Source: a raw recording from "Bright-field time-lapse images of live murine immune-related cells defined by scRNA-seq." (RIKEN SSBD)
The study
The depositors filmed single live mouse cells without labels, then isolated each with an automated cell picker and assigned its type by single-cell RNA sequencing. One set covers three cell lines (T cell, leukemia, hematopoietic progenitor), the other primary blood CD4+ T, CD8+ T and B cells.

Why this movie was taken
It is one of many recordings pairing a cell's appearance over time with its sequenced type, and was not chosen for any event. This cell was typed as the hematopoietic progenitor line; the three lines were apparently imaged as a mixture (inferred from the file name). No treatment or stimulus is recorded; medium, temperature and substrate are unknown. Greyscale transmitted light, 20x objective, one focal plane: brightness is optical contrast and depends on focus, not a reporter. 30 frames, 1 min apart, 0 to 29 min. The field is 32 x 32 µm, enlarged 4x from 100 x 100 pixels (0.08 µm per pixel as shown), with fixed contrast and no averaging. The crop appears re-centred on the cell in each frame, so travel across the dish cannot be measured. No internal structures are labelled.

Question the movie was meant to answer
What do this cell's outline, size and internal texture look like over 29 min, and do they change?

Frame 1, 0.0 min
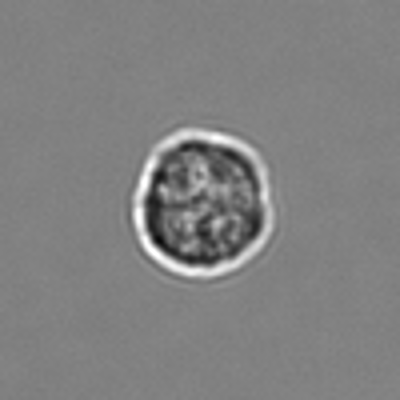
This is a single mouse hematopoietic progenitor-line cell, the kind of immature blood cell that grows in suspension and, in culture generally, keeps dividing rather than maturing. Such cells usually carry a large nucleus in a thin layer of cytoplasm packed with ribosomes, mitochondria and vesicles. Beneath the membrane, an actomyosin cortex holds the cell round under tension. Where the cortex weakens or contracts locally, the surface can bulge or ruffle, and motors and thermal motion keep shuffling the contents. With no stimulus recorded, the movie probes this baseline activity: whether outline, size and texture hold or shift over 29 min in a cell whose identity was later read from its RNA.

The cell now looks intact and rounded, about 11–12 µm across including its bright refractive rim. That unbroken rim suggests a sealed membrane around dense cytoplasm, though it does not prove viability. The outline is slightly angular, with shallow flattenings and a slight notch on one flank, so the cortex is probably not uniformly tense; no bleb, long protrusion or cleavage furrow is evident. The mottled interior fits a cell crowded with organelles and chromatin, but no nuclear boundary can be picked out, so neither the nucleus nor the cell-cycle stage can be assigned.

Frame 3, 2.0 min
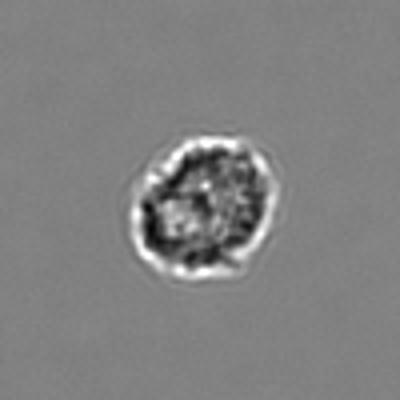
The cell is actively remodelling its surface: within two minutes the smooth, rounded outline becomes irregular and slightly elongated, with no obvious overall swelling or shrinkage. By 1 min the even rim has broken into brighter and fainter stretches, with faint edges extending outward at two sites. By 2 min one flank is flattened and notched, and a short pointed fold or ruffle projects from roughly the opposite side. The edge features change site from minute to minute, so local actin assembly and actomyosin contraction are probably reshaping the cortex. A pressure-driven bleb would more typically be a smooth, round bulge, which is not evident here.

The contents have also rearranged: a pale, mottled region about 3 µm wide now lies off-centre beside a denser band. It could be part of the nucleus or a cluster of organelles, and rolling or a focus shift of this loosely held cell could bring it into view. No furrow indicates division.

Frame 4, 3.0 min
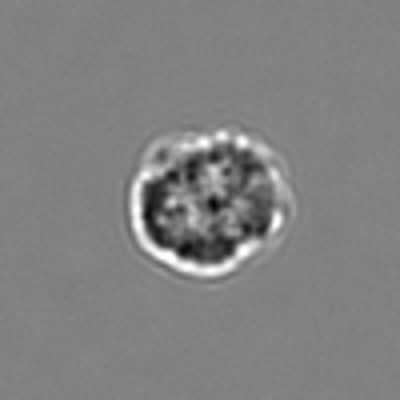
The cell is now pushing out new surface at two sites while withdrawing it at another, so its remodelling is continuing rather than settling. The flank that was flattened and notched a minute ago carries a low, rounded extension about 3 µm wide, and a shallow crescent has spread along the side facing away from it. The pointed fold is no longer distinct: near its site the rim is interrupted and overlain by the end of the crescent, whereas the margin between there and the rounded extension is smooth and continuous.

The crescent looks paler and less granular than the body, and the body's edge can still be partly traced beneath both extensions, so they are probably thin. The rounded one is not empty: it holds a dark spot about 1 µm across, perhaps a granule or a first pocket of cytoplasm. Actin-driven lamellae or ruffles would look like this. Their smooth contours also make blebs, where pressure lifts membrane off the cortex, more plausible than they were at 2 min; one-minute sampling cannot decide.

The pale off-centre region has broken into scattered patches, which weakens its reading as a stable nucleus, although rolling or refocusing could also explain this. The main body shows no clear size change.

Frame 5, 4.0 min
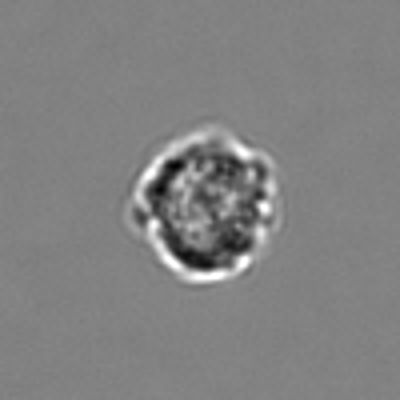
The cell is still turning over its protrusions within a minute. The rounded extension present at 3 min has gone, leaving that flank nearly straight with a continuous rim. The crescent on the other side has shrunk to a thin, faint edge. Meanwhile a blunt peak has formed between these two sites, a small rounded knob sits beside it, and a bump about 1–2 µm across interrupts the margin that was smooth before. Local actin assembly followed by myosin-driven retraction would explain this. The small rounded knobs also fit short-lived blebs, which a re-forming cortex can pull back in. Alternatively, the whole cell may have rolled, carrying the older extensions to new positions; one-minute sampling cannot exclude this.

The body is now less broad and slightly taller, so it has changed shape without clear volume change. Its paler, finely mottled centre is again partly bordered by denser bands, compatible with a nucleus ringed by cytoplasm, but a shift in focus or orientation could produce the same pattern.

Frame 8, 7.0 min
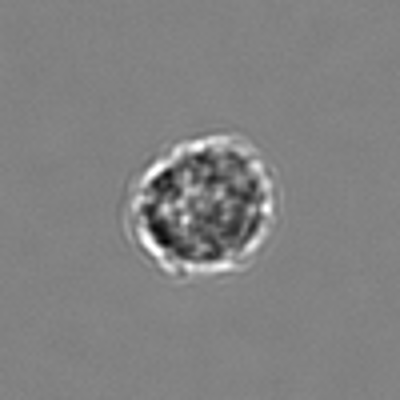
The cell alternates between a nearly smooth surface and a ruffled one, rather than roughening steadily. By 5 min the knobs and bumps are gone and the cell is almost round, with one shallow flattened flank. By 6 min that flank has filled out and a single blunt peak has risen elsewhere; by 7 min the peak is gone and the margin is uneven again, with short, thin folds at several sites. Cortical tension probably rounds the cell as protrusions are withdrawn, before local actin assembly or brief cortical weakening lifts the surface again.

Focus may exaggerate this cycle, because the broad, even rim at 5 and 6 min could hide fine folds; the smooth-to-irregular change I reported over the first two minutes carries the same caution. The changing flank and peak are harder to explain by focus alone, though rolling could contribute.

A ring-like feature 2–3 µm across at 6 min does not persist, so it identifies no organelle. The cell stays about 11–12 µm across, without a furrow.

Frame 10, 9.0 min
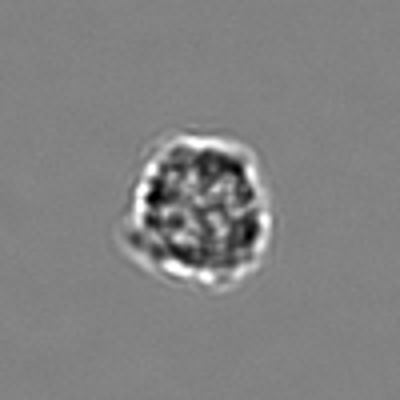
The cell is now making larger, more sharply defined protrusions, but each site still turns over within about a minute. By 8 min a tapered extension about 2 µm long has grown from one flank, with small knobs elsewhere on the margin. By 9 min that extension is gone and its flank is nearly smooth, while a broad-based, pointed one stands on roughly the opposite flank, close to where a knob sat a minute earlier. That knob may have widened into it, although rolling could have carried the first extension around.

Both extensions contain dark material, and the second looks continuous with the body, so thicker cytoplasm may be entering them, unlike the pale edges at 3 min. Tapered tips favour actin-driven pushing; the small knobs could still be blebs.

A very dark inclusion, about 2 µm across near the margin at 8 min, is absent at 9 min, when the interior is coarser; a vesicle or granule passing through focus could explain it. The body keeps its size, with no furrow.

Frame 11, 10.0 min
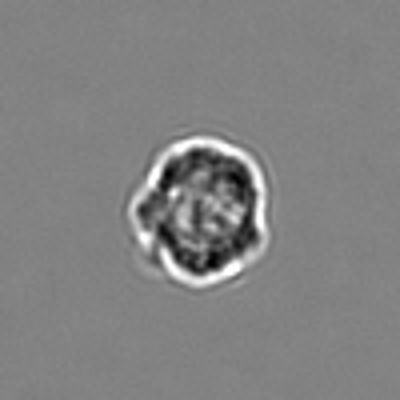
The cell is drawing its pointed extension into a blunter, rounded lobe while the rest of its surface smooths. The lobe, about 4 µm wide at its base and 2 µm high, sits on the same flank, slightly displaced. If the two are connected, this protrusion has outlasted the roughly one-minute turnover I described earlier, changing shape rather than vanishing; a new lobe beside a retracted one, or slight rolling, remains possible.

The lobe holds dark material and has its own bright rim, so cytoplasm has probably entered it. Its rounded form makes a pressure-driven bleb more plausible than at 9 min, though a broad actin-driven lobe would look similar. A cleft at one end, beside a faint flap, suggests folded or partly withdrawn membrane. A low corner also projects on the opposite flank.

A pale, finely mottled centre within darker material has reappeared, compatible with a nucleus ringed by cytoplasm, but the more even rim suggests that focus also shifted. Overall size is little changed.

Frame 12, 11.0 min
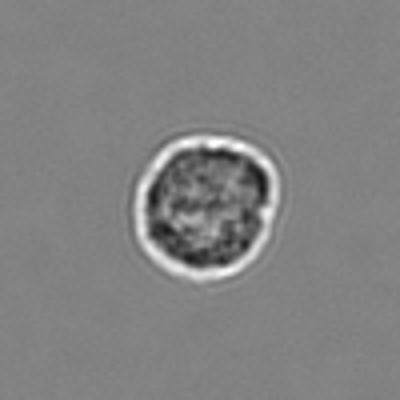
The cell has returned to a nearly round, smooth state, as it did at 5–6 min, so even its largest protrusions so far are reversible. Within a minute the rounded lobe, the faint flap beside its cleft and the low corner opposite have all gone, leaving a continuous rim along the lobe's former flank. No detached fragment lies nearby and the body remains about 11–12 µm across, so the lobe's cytoplasm was probably drawn back in rather than shed. Myosin contraction of a cortex rebuilt beneath the membrane could do this whether the lobe was a bleb or actin-driven, though rolling could also have hidden it above or below the body.

Rounding is incomplete: a small notch indents the opposite flank beneath a broad, low shoulder, perhaps a local crease in the cortex. The interior is finer and less contrasted, with a paler centre and dark patches near the margin; refocusing could contribute, and no nuclear boundary or furrow is clear.

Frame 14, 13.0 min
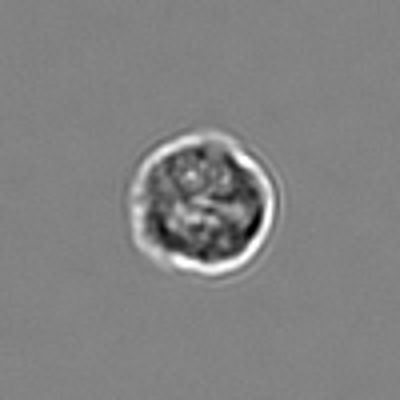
The cell has gone from a brief smooth phase back to lifting low, thin-looking surface bulges, so the cycle of rounding and renewed protrusion continues. By 12 min the notch I called a possible cortical crease has filled out, so any fold there was transient; the cell is nearly round, with one flank flattened. By 13 min that flank carries a faint, shallow swelling, and a second bulge about 3 µm wide has risen elsewhere, set off by a sharp dent.

The second bulge is paler and smoother than the body, so it probably holds organelle-poor cytoplasm. Its rounded outline and abrupt edge fit an early bleb, where membrane lifts off a weakened cortex, but a low actin-driven ruffle remains possible.

Inside, two granular, rounded domains, the larger about 3 µm across, now appear beside a pale, streaky region. They could be vesicle clusters or parts of a lobed nucleus, brought into view by rolling or refocusing. Overall size is unchanged, without a furrow.

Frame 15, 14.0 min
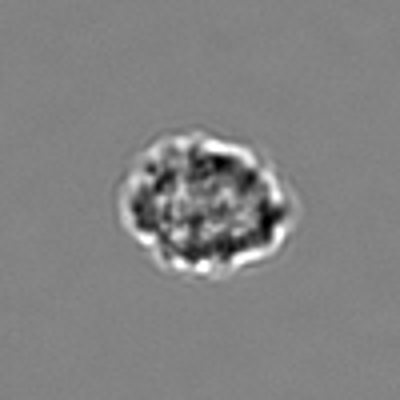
The cell has shifted from a few local bulges to ruffling around much of its surface, and has lengthened along one axis. It now spans roughly 14 by 12 µm, against about 12 µm in every direction a minute ago. Its outline thus covers about 14% more area, probably because the cell has flattened or extended thin folds rather than gained volume.

The flank with the shallow swelling now carries a broad, scalloped lobe containing dark material, so that swelling may have grown and taken in cytoplasm. At the opposite end, a dark wedge reaches through a gap in the rim beneath a faint cap. The sharply dented bulge has gone without ballooning, and the many thin, uneven edges favour actin-driven ruffling, though small blebs remain possible.

The two granular domains have disappeared, so they were probably not fixed structures in this view; rolling or refocusing could have hidden them. A pale, mottled centre again lies within darker bands. No furrow accompanies the elongation, so division is not indicated.

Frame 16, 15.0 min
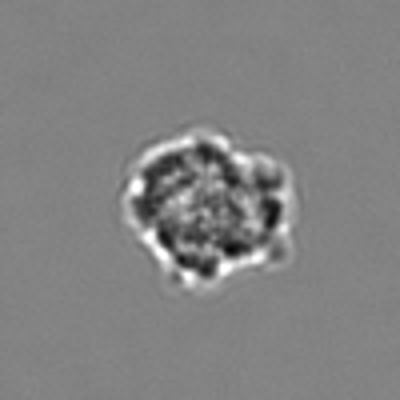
The cell is replacing widespread ruffling with separate rounded lobes, most of them at the end where the dark wedge reached through the rim. There, a lobe about 3 µm wide has risen beside a cleft, with a fainter knob, 1–2 µm across, further along. A dark-filled bulge and a tiny knob also push out from an adjoining flank. The broad, scalloped lobe at the other end has not been fully withdrawn: it has become a smaller, smoother corner, still filled with dark material and edged by a mostly continuous rim.

These rounded contours and sharp clefts make pressure-driven blebbing more plausible than at 14 min: the cortex may be yielding locally while contraction elsewhere pushes cytoplasm outward. The dark contents mean the larger lobes are not just thin membrane folds, although folded actin-driven lobes could look similar and rolling could have moved older ones.

The cell is still long, but it has also broadened: it spans roughly 14–15 by 13 µm including its protrusions, and its outline covers about a fifth more area than when it was near-round at 12 min. The finely mottled centre is still bordered by dark patches, without an identifiable nucleus. The clefts stay at the edge, so they do not indicate division.

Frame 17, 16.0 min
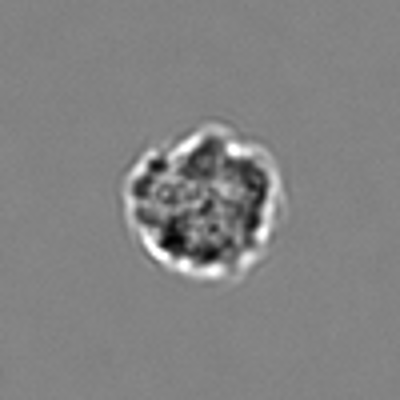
The cell has pulled in its largest lobes within a minute and become more compact, probably because the cortex is contracting, but its surface is not yet smooth. The wide lobe at one end has sunk to a low, rounded shoulder, the fainter knob has gone, and so have the dark-filled bulge and tiny knob on the adjoining flank. The cell now spans about 12–13 µm both ways, with no detached fragments nearby, so their cytoplasm was probably drawn back by myosin contraction of a re-formed cortex. In other blebbing cells, expansion takes about 10–30 s and retraction 1–2 min [PMC4632591], a time course these losses could fit. Rolling could also have hidden some lobes.

Rounding is not uniform. A blunt, dark-filled peak, about 4 µm wide at its base, rises where dark material already reached the rim a minute ago, so cytoplasm may be pushing further out there. Beside it the margin is newly notched, perhaps a crease between contracting and protruding cortex, and faint flaps remain elsewhere on the edge. Actin-driven pushing or pressure could shape the peak.

A ring 1–2 µm across inside could be a vesicle, but focus may have revealed it. No furrow crosses the body.

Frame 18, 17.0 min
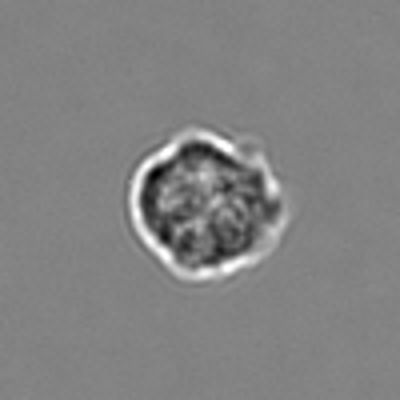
The cell is now concentrating new protrusions on one side while the rest of its surface smooths, so it is briefly polarised rather than ruffling all round. The dark-filled peak has subsided into a broad, low corner and the notch beside it has filled, which supports a transient crease. A smooth, continuous rim now covers the flank beyond, probably because cortical tension has evened out there.

On the opposite side, a faint knob about 2 µm across stands outside the rim. Further along, a pale swelling about 4–5 µm long has lifted off the body, with dark material reaching into one end through a gap in the rim. A bleb being entered by cytoplasm would look like this, and so could a thin actin-driven fold beside thicker cytoplasm.

The small ring has gone, and an oval, streaky domain 3–4 µm across has appeared, resembling those at 13 min; rolling or refocusing could expose such a domain repeatedly. The cell still spans 12–13 µm, without a furrow.

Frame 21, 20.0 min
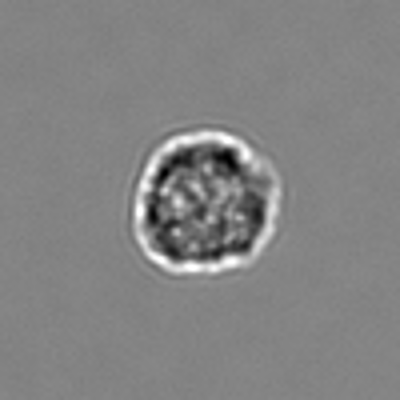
The cell has completed another round of withdrawal, rounding and renewed protrusion. By 18 min the faint knob and pale swelling are gone, so the one-sided activity I called polarised was brief. The rim is continuous, and at 19 min the cell is almost circular, about 12 µm across, with one small dent. Myosin contraction of a continuous cortex probably drew the extensions in, although rolling could have hidden them.

By 20 min the margin is uneven again, one flank has flattened, and a low swelling about 2–3 µm wide interrupts the rim on the side that bulged at 17 min. The cortex there may still be weak, or actin may be assembling again. Its faint, rounded edge fits an early bleb or a thin fold.

Near-round phases at 5–6, 11–12 and 18–19 min hint at recurring relaxation, but three are too few to establish a rhythm. The interior turns fine and even at 19 min, then coarse with bright specks, so focus may exaggerate the cycle. No furrow appears.

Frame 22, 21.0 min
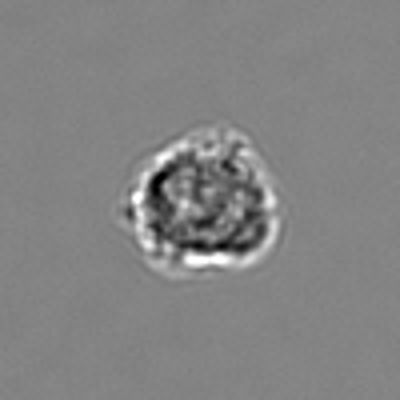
The cell has gone from one small swelling to protruding at several sites within a minute, and its outline is now roughly triangular. A pale cap about 5 µm wide and 2 µm high covers one side. The body's edge can still be partly traced beneath it, lying slightly further in than the former rim, so dense cytoplasm may have drawn back as thin, organelle-poor surface spread. A dark streak crosses the rim at one end of the cap, perhaps cytoplasm starting to enter.

A second pale crescent lines the opposite side, and a dark-centred knob 1–2 µm across projects from an adjoining flank. The low swelling at 20 min has gone or merged into the cap, so that site gives little support for a lasting weak spot. Broad pale edges suit actin-driven folds; the knob could be a bleb.

The straight, bright flank may be contracting, though tilt or focus could brighten it. With protrusions the cell spans 12–13 µm, and its slight indentation is not a furrow.

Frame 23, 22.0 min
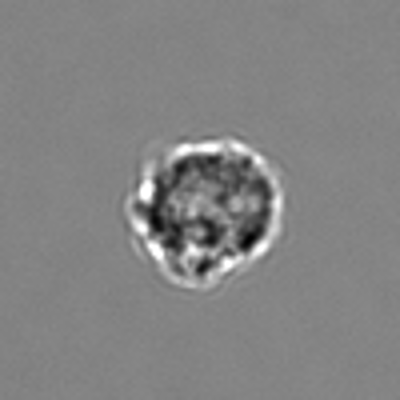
The cell is drawing in its broad, thin surface on one side while cytoplasm probably fills a protrusion on the other. The pale cap has gone, leaving a smooth, bright, gently curved margin, so the dark streak at its end did not lead to a lasting lobe.

Opposite, where the pale crescent lay, a blunt lobe about 4–5 µm wide now contains dark patches. If it grew from that crescent, thin surface has been filled rather than withdrawn. The lobe sits slightly toward the formerly straight, bright flank, so it could be new, or moved by rolling. The knob's site also persists: dark material now reaches through a gap in the rim beneath a thin cap, consistent with cytoplasm entering a bleb or a small actin-driven lobe.

Contraction near the cap could have helped push cytoplasm into these sites, but flow is not visible. A dark ring around a pale spot inside could be a vesicle or a focus effect. With its protrusions the cell spans about 13 by 12 µm, without a furrow.

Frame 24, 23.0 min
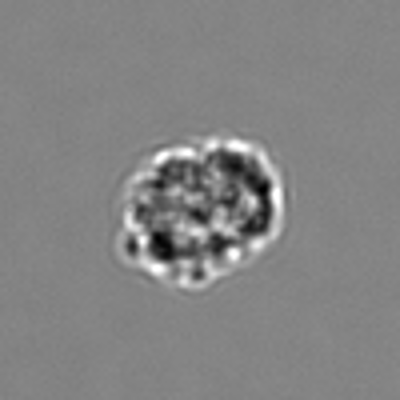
The cell is elongating as it makes a new rounded protrusion and its neighbouring flank broadens. It now reaches about 14–15 µm along one axis but stays near 11–12 µm across it, and its outline covers about 10% more area than a minute ago, probably through flattening or new folds rather than added volume. A dark-centred knob about 2 µm across stands at one end, where only a faint edge lay outside the rim a minute ago. A bright partition separates its contents from the body, so a narrow-necked bleb filled with cytoplasm is plausible. An actin-driven fold seen end-on, or the older protrusion carried about 3 µm along the margin, could look similar.

The site where dark material had crossed the rim no longer stands out: the flank has filled out around it, so that protrusion may have merged into the body. The blunt lobe keeps its place but holds less dark material, which may mean cytoplasm is leaving it.

The margin smoothed by withdrawal of the cap is newly notched, perhaps a crease where the cortex contracts locally. No matching indentation lies opposite, so despite the elongation it is not a division furrow. The interior is coarser, possibly through refocusing.

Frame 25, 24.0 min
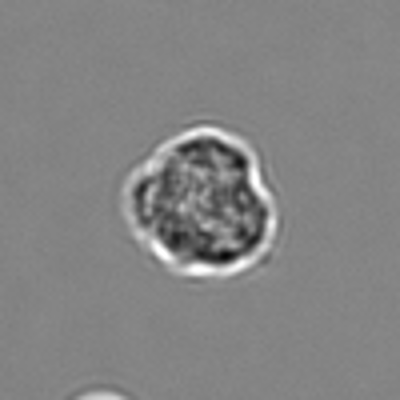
The cell has shortened and withdrawn its small protrusions but kept broad bends in its outline, so this time its surface smooths without the cell rounding up. It now spans about 13 by 12 µm, having reached 14–15 µm a minute ago. The dark-centred knob and the blunt lobe have gone, with no fragment beside the cell, and a continuous rim now encloses three broad bulges. Myosin contraction of a re-formed cortex probably drew the protrusions in, though rolling could have hidden them.

One bulge, about 6 µm wide, lies near the knob's former site. A pale, curved line separates its dark outer strip from the body, perhaps an older cortex beneath a bleb that cytoplasm has entered, or a fold.

The notch seen at 23 min has gone, supporting a transient crease, unless it rolled to the new, wider concavity about 5–6 µm along the margin. A shallower dip lies roughly opposite, but no cleft crosses the body, so division is not indicated. The finer interior and more even rim suggest some refocusing.

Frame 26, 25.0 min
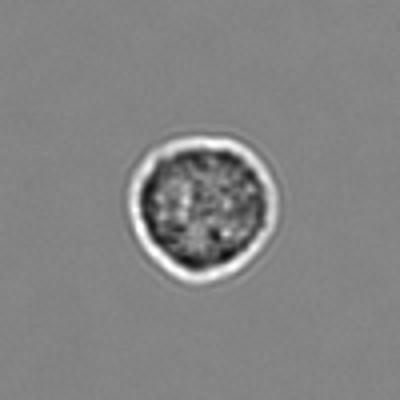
The cell has now rounded up, so the bent, smooth outline at 24 min was probably a step toward rounding rather than a separate resting shape. The three broad bulges have merged into one nearly circular contour, and the wide concavity and the dip opposite it have filled out, which further weakens any reading of division. Contraction and evening-out of tension in a continuous actomyosin cortex would produce this, although rolling could have turned the bends out of view.

The pale line inside one bulge has gone, and dark cytoplasm now runs up to the rim there. An old cortex dismantled beneath a bleb would fit, as would an unfolded crease. A small step in the rim and a blunt low corner remain.

Counting the rounded start at 0 min, this is the fifth near-round phase, and the gaps between phase centres have been about 5.5, 6, 7 and 6.5 min, which makes recurrence more than a hint. The broader, even rim suggests that focus shifts too, but focus alone is unlikely to make whole bulges come and go. Size stays about 12 µm, with no fragment shed; no nucleus can be identified.

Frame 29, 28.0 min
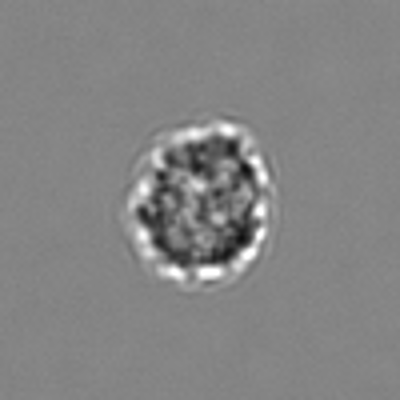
The cell has left its rounded phase in two steps, first bending as a whole and then ruffling over much of its surface. At 26 min it keeps a smooth, continuous rim but becomes roughly triangular and slightly more compact, about 12 by 11 µm, with one flank flattened, so cortical tension probably turned uneven before small folds appeared. By 27 min the rim is broken into short segments, and a pale swelling about 3–4 µm long stands on the formerly flattened flank. By 28 min that swelling has subsided, while segmented edges and faint outer folds surround most of the cell.

A broad, dark-filled lobe now rises at one end, set off by a step, and a dark tongue reaches the rim on an adjoining flank, so cytoplasm may be entering new surface. Widespread thin edges favour actin-driven ruffling, as at 14 min; the earlier swelling could have been a bleb. Refocusing probably sharpens the contrast, but not the changed outline.

Pale branching bands inside at 27 min do not persist, so they define no nucleus. The cell has lengthened to about 14 by 12 µm, without a furrow.

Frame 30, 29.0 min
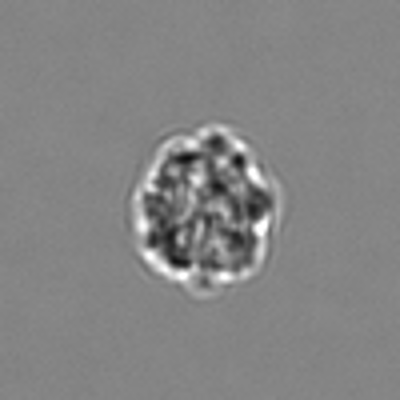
The cell ends the recording by gathering its widespread ruffling into a few separate lobes, as it did between 14 and 15 min. The broad, dark-filled lobe has narrowed to a rounded one about 3 µm wide, beside a new cleft. At the opposite end, a pale, dark-centred knob 2–3 µm wide has risen where the rim was already interrupted a minute ago. On an adjoining flank, dark material bulges beneath a thin, pale cap.

The knob's link to an earlier gap suggests that the cortex yielded there and cytoplasm began to follow, as in a bleb; an actin-driven lobe remains possible. Elsewhere the rim is more continuous, so folds there were probably withdrawn.

The interior is coarser and streaky, perhaps through refocusing, with no identifiable nucleus. The cleft does not cross the body, so division is not indicated. Over 29 min the outline kept changing reversibly, without sustained change in body size, whereas texture changes remain inseparable from focus and rolling.

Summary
This hematopoietic progenitor-line cell behaves like a loosely held, soft body whose surface is continually rebuilt. Its actomyosin cortex probably sets the shape: even tension rounds the cell, while local actin assembly or cortical weakening lifts folds and lobes that contraction then withdraws. The cell began rounded at 0 min and was irregular by 2 min. It was nearly round again at 5–6, 11–12, 18–19 and 25 min. Between these phases it protruded: tapered extensions at 8–9 min, the second possibly becoming a lobe at 10 min; widespread ruffling at 14 min and separate lobes at 15 min; a pale cap at 21 min, with dark-filled lobes opposite and nearby at 22 min; elongation with a knob at 23 min; and ruffling at 28 min, again followed by lobes at 29 min. Most protrusions vanished within one to two minutes, without visible shedding. No division furrow appeared. Actin and myosin were not labelled, so these mechanisms are inferred from shape.

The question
The movie answers the question partly. For outline the answer is clear: it changed repeatedly and reversibly, from rounded at 0 min to a pointed extension at 9 min, lobed at 15 min, mostly smooth with local lobes at 22 min and lobed again at 29 min. For size, the near-round cell measured about 12 µm across each time. Protrusion and elongation raised the longest span to about 14–15 µm, at 14–15, 23 and 28–29 min, and the outlined area by up to about a fifth. No sustained growth or shrinkage was seen, but volume cannot be measured in one plane. For texture the answer is weak: the interior switched between fine and coarse and kept almost no recognisable pattern from one minute to the next. A simple spin in the plane of view does not explain that, but refocusing, tumbling or real movement of the contents could, and no nucleus could be identified. One cell cannot show what typifies its line: three other recordings of this line differ, one protruding strongly for about 17 min and then staying rounder and smoother for some 10 min.

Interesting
1. Near-round phases recurred about every 6.5 minutes, five times counting the start, more regularly than random fluctuation would give; five other recordings checked (three of this line, one leukemia, one T cell) showed no such recurrence. Cycles of cortical contraction and relaxation could cause it. Single blebs elsewhere expand in about 10–30 s and retract in 1–2 min [PMC4632591], so one bleb's life would not set this pace. Loss of microtubules makes suspended B cells contract, and in non-adhering cells such contractions depend on the RhoA pathway [PMC2705188], so slow changes in that pathway are one guess. Confidence is moderate for recurrence in this cell and low for the cause; focus drift could contribute. Longer, faster z-stacks with actin and myosin reporters, with and without a ROCK inhibitor, would test this.

2. Dark material sometimes appeared where pale surface or a rim gap had been (13–14, 21–22 and 28–29 min), so cytoplasm may follow membrane into new protrusions. Confidence is moderate for the sequence, low for the mechanism. Membrane and actin imaging every second or so could separate blebs, which start without actin, from actin-driven lobes.

3. Vigorous protrusion occurred with no recorded stimulus, visible fragmentation or lasting shrinkage. This could be ordinary motility, a search for adhesion, or mild stress. Confidence is high for reversibility, low for the cause. Annexin V and viability dyes, controlled temperature, and adhesive versus non-adhesive substrates would help distinguish these.

